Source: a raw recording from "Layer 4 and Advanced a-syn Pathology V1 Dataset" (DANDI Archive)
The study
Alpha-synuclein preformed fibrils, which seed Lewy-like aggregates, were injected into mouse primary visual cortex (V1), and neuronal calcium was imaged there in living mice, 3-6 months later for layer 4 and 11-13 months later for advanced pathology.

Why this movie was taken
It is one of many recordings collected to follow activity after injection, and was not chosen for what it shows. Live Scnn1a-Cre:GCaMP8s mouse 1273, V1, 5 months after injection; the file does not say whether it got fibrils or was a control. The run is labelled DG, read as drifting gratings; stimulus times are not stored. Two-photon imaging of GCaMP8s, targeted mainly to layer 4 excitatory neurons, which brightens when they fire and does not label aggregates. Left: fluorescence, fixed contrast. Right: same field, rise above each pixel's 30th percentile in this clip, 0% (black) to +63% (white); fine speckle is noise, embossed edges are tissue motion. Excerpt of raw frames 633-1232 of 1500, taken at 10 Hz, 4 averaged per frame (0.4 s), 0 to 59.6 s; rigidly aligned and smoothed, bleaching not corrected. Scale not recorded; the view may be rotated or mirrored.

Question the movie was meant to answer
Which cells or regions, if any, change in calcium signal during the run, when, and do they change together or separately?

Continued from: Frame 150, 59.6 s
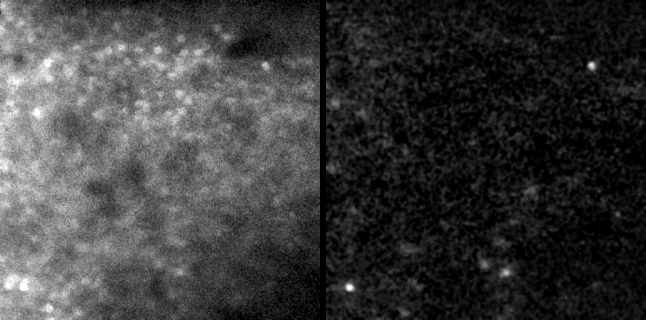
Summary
Layer 4 excitatory neurons receive thalamic visual input and excite one another under inhibitory control. Firing admits calcium, which GCaMP8s reports as a fast rise and slower fade. Over this minute the network produced sparse, staggered bursts beneath repeated diffuse rises of about 10 to 25%. An edge pair stayed active until about 9 s, one of its cells from the start, while crowded-region somata took turns from 6.4 to 9.6 s. The broadest recruitment came at 8.4 to 9.2 s, with a second broad one at 34.4 s. Activity fell nearly silent by 12.0 s, and a different set had fired by 14.8 s. The rise near 18 s recruited few strong cells. Single cells also fired against a falling field, at 26.8 s, 32.4 s and 49.2 s. By 59.6 s a corner soma and one beside the vessel-like gap were bright. Different tuning and local inhibition probably separate the cells. The diffuse rises may combine neuropil activity, driven by gratings or arousal, with small movements or an instrument-wide brightness change; defocus and blood volume fit them poorly.

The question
The movie answers this partly. Individual somata clearly change, in the crowded region, the lower field and at the edges, and mostly separately. The clearest cases are somata that stay bright while the field falls or is dim: the edge pair at 4.4 s, the soma away from the gap at 26.8–27.2 s, the gap-ward soma at 32.4 s, the edge cell at 43.2 s, and the corner soma at 57.2 s. Some fire together, notably at 8.4–9.2, 34.4 and 52.4 s. Diffuse signal changes together across most of the field, as between 17.2 and 18.4 s, but its neural share is unresolved. Without stimulus times, no change can be tied to a grating, nor, without treatment, to alpha-synuclein.

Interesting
1. Some cells fire repeatedly. One crowded-region soma fires at 14.8 s, from 22 to 26 s, at 30.0 s and near 51 s. A second, nearer the gap, fires at 24.4–26.4 s and again at 32.0–32.4 s. The corner soma is weakly active near 6.8, 26.4 and 50.0 s before its long burst from 56.8 s. A recurring preferred grating could explain this. I am confident of the recurrence, not the cause; aligning traces to stimulus times over many trials would test it.

2. Many brightly labelled somata hardly change, including the corner soma's neighbour. They may be untuned to the stimuli shown, silent, or so full of indicator that their responses are blunted. The observation is fairly secure, the explanation open. Varied stimuli, then nuclear filling and expression checked histologically, could separate these.

3. Shared rises do not reliably recruit somata: few at 18.4 s, many at 8.4–9.2 and 34.4 s. In layer 2/3 of mouse V1, neuropil is far more coherent over distance than cells are (PMC5519560), so weak, widespread input could produce the sparse case. Inactive somata gain contrast during the rises, which argues against defocus, and falls within 0.4–0.8 s are too fast for blood signals, which take 2–3 s (PMC9235295). Yet even the vessel-like gap changes by the same fraction, so out-of-focus light or a gain change could contribute. Similar fluctuations occur in other recordings of this dataset, from this mouse and two others, so they are not peculiar to this run. My confidence is moderate. Pupil and running records, a calcium-independent red label and neuropil-corrected traces would help.

